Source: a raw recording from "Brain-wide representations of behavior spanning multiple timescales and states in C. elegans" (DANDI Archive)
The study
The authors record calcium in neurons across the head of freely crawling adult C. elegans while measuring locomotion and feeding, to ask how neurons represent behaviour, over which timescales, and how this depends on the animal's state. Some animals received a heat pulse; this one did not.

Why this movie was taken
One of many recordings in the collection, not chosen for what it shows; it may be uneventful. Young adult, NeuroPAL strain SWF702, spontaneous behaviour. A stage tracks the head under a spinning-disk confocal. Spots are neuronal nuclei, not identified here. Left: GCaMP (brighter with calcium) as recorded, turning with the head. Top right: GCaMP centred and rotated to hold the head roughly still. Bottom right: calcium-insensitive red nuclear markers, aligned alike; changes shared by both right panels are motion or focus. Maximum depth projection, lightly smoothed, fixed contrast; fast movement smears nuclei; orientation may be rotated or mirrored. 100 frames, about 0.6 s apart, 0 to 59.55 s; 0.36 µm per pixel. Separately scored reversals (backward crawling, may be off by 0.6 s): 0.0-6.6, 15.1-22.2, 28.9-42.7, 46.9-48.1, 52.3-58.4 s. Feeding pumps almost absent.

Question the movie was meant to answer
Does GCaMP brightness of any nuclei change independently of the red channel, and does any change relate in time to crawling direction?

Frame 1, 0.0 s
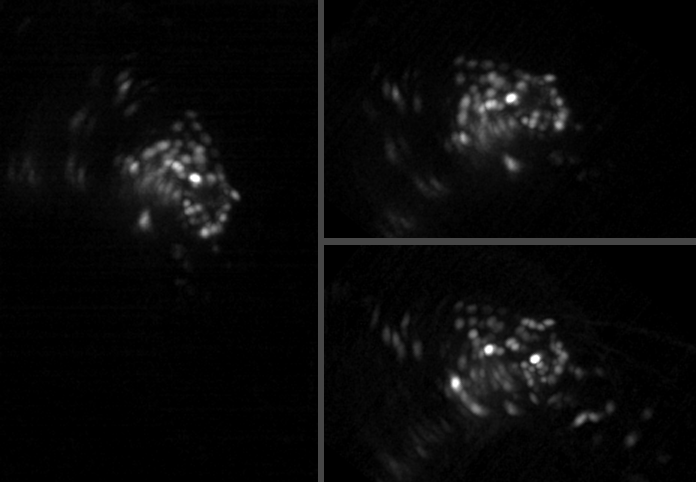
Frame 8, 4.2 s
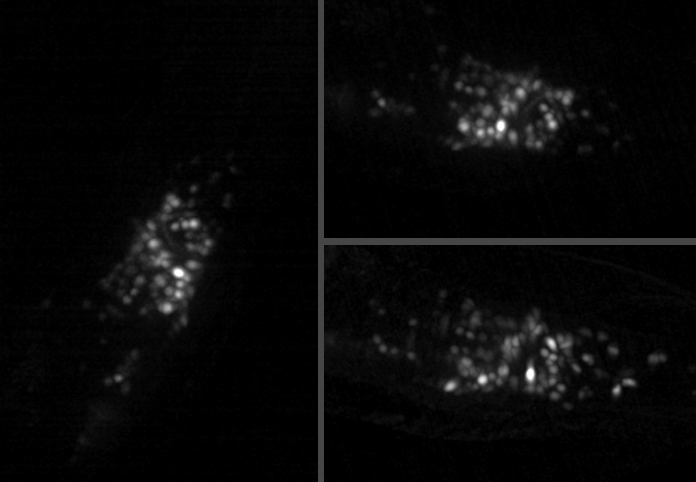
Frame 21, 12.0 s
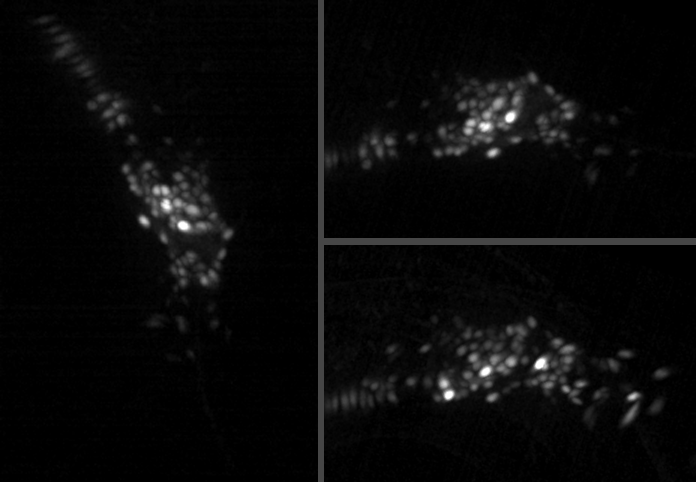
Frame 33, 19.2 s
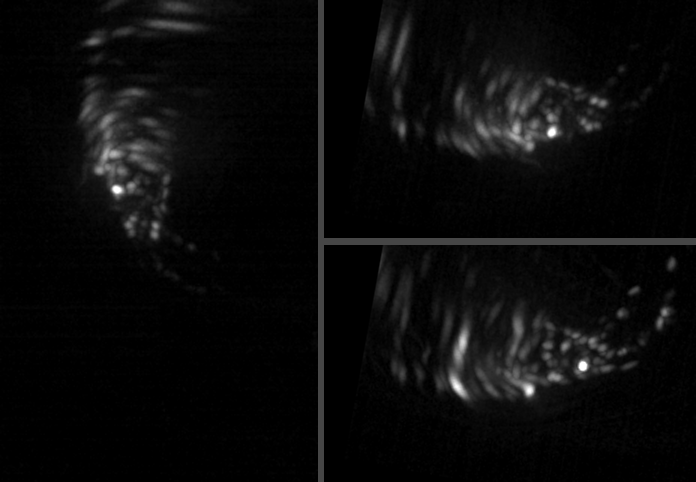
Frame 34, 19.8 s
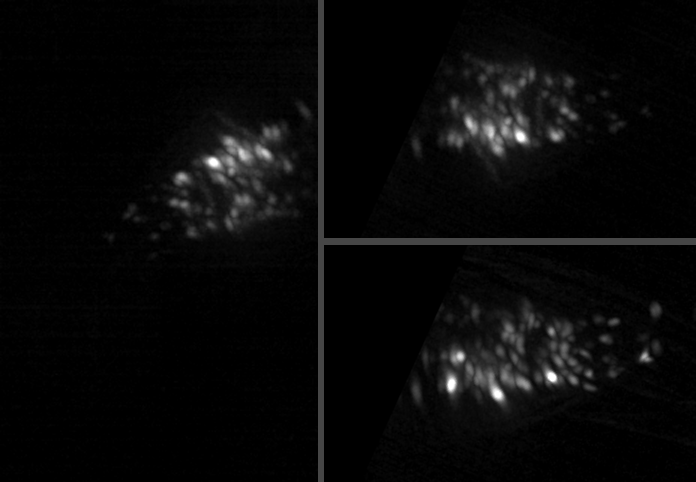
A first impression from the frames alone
One ventral-edge nucleus gains GCaMP relative to red in every long reversal and loses it in forward crawling. Seen in frames, as measured in the notes: GCaMP-to-red rises about 1.2 to 1.8 by 6.6 s, 0.7 to 1.4 (15.6-22.3 s), 0.9 to 1.7-1.8 (30.1-42.7 s) and 0.7 to 1.4 (52.3-58.3 s), and falls between reversals. Red shows no consistent trend over the same intervals, and the ratio climbs under both bend directions. Established: reversal-active head neurons exist (AVA, RIM, AIB). Inference: this cell follows reversals slowly. Its raw flares at turns are mostly shared by red and would mislead a GCaMP-only reading.

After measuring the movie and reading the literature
Ventral head neuron charges up during backward crawling
In one freely crawling worm, an unidentified nerve cell on the belly-side edge of the brain showed a rising calcium-sensitive signal, relative to a reference colour, in all four long bouts of backward crawling and a fall between them, resembling what is already described for known backward-crawling neurons.

First, what is missing: there is no 3D tracking, no calcium-insensitive GFP strain, no neuron identity and only one minute of one worm. What follows is one nucleus seen in depth projections.

Within those limits the observation holds. In 76 usable frames of 100, the nucleus's green-to-red ratio rises in 4 of 4 long reversals (1.2 to 1.9, 0.7 to 1.4, 0.9 to 1.65, 0.8 to 1.4) and falls in 3 of 3 intervals between them, one of which contains a short untestable reversal. A background-free slope, and the ratio divided by the surrounding ganglion's ratio, keep all seven signs. The correlation with a leaky, 8 s reversal signal is 0.86, and no shift of 8 frames or more exceeds 0.26.

Some measurements pull the other way. Green alone does not follow reversals (r 0.16), so the claim rests on the ratio. In the first reversal the ratio rises because red falls; in the other three green rises. In the second reversal the neighbouring ganglion's ratio rises too, and dividing by it leaves only a weak trend (rho 0.32). Nose position has a small effect. Dropping the first reversal leaves the correlation at 0.86.

Could the processing have produced it? Maximum projection takes green and red maxima separately, so overlap or depth could shift the ratio; the nucleus is isolated and background subtraction changes little, which makes this unlikely but not excluded. Saturated frames slightly lower three values; removing them gives 0.88. The minute is an excerpt, so the rule may not hold over the whole recording. No averaging was used.

The likeliest cause, about 85%, is real calcium in a reversal-active neuron. That is inferred. How slow the neuron itself is remains open: the indicator is nuclear and the decay is poorly constrained, 4 to 10 s with wide errors.

The cell is not unique: another region in this worm does the same. Of five other movies, two show a similar ventral-edge region clearly, one marginally, one not, and one has its peak elsewhere. Three of those five worms had a heat pulse, and homology is untested.

The nearest paper opened, PMC8439659, describes AVA calcium starting with backward crawling, peaking near its end and slowly decaying. AVA is not expected at the ventral edge, so this is probably another reversal cell, but of a known kind. What remains new is only its position and unknown identity. The source paper could not be opened; its deposited labelled traces could settle the identity.

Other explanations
1. Depth, roll or bend changing the green/red ratio (0.08). For: red varies several-fold; reversal 1's rise comes from red; neighbours' ratio rises in reversal 2 (rho 0.82); nose position has t -2.0. Against: the cell/neighbour ratio still follows reversals (r 0.80); log red has t 0.7; the ratio climbs with the nose on either side (about +54 to -29 px in reversal 1).
2. Background or overlap in the projection (0.04). Against: isolated nucleus, subtraction changes little, and the background-free slope keeps all seven signs, though more weakly (r 0.75; 2 of 100 shifts as good).
3. Coincidence of a slow rhythm with reversals (0.03). Against: circular shifts. For: four usable long reversals only.
4. Slowness wholly from nuclear GCaMP, not from the neuron: about even odds, within the best explanation. Cannot be separated here.
5. Identity: AIB or RIS would fit a ventral location; AVA is not expected at the ventral edge (established knowledge). Undecided.

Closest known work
Nearest opened: PMC8439659 (passages). It states that AVA shows large calcium transients that begin at onset of backward locomotion, peak around its end and then slowly decay, citing earlier studies, and it uses red-channel correction and GFP controls in moving worms. Same: rise in reversal, slow fall, whole-head recording. Differs: identified AVA, 3D tracking, GFP control; here the cell is unidentified, at the ventral edge, and its maxima come 1-4 s before reversal end. Left as new: only that an unidentified ventral-edge cell does this in one worm.
PMC8570696 (opened, passages): AIB, AVA and RIM active during reversals.
PMC13277833 (opened, passages): neurons in strain SWF702 integrating aversive stimuli over seconds to a minute; stimulus-driven, not reversal-driven.
PMC12768384 (opened, passages): premotor model citing and reprinting the source paper; no matching cell in the passages.
PMC13661047 (opened, passages): AVA-correlated backward cluster.
PMC10836760 (source paper): could not be opened.

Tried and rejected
- Uniqueness of the cell: rejected. A second region at (179,122) in the same movie correlates about as well in the registered maps (0.60 against 0.64), and other worms have reversal-following regions.
- Optical-flow maps: the cell is the strongest peak (r 0.61 at tau 8 s; shifted-map 99th percentile at most 0.37), but registration is imperfect (median red correlation 0.82), so direct tracking was preferred. The main-movie maximum and the shifted percentiles are different statistics; a check repeats the comparison with matched maxima (0.59 against at most 0.40).
- Direct tracking in rec_16049371: r 0.78, but distant shifts reach 0.75, and the automatic rule may mix two nuclei; not counted as independent proof.
- A firm 4-5 s decay: withdrawn after free-floor fits.
- Frame 86 removed for lack of signal; the usable count is 76.

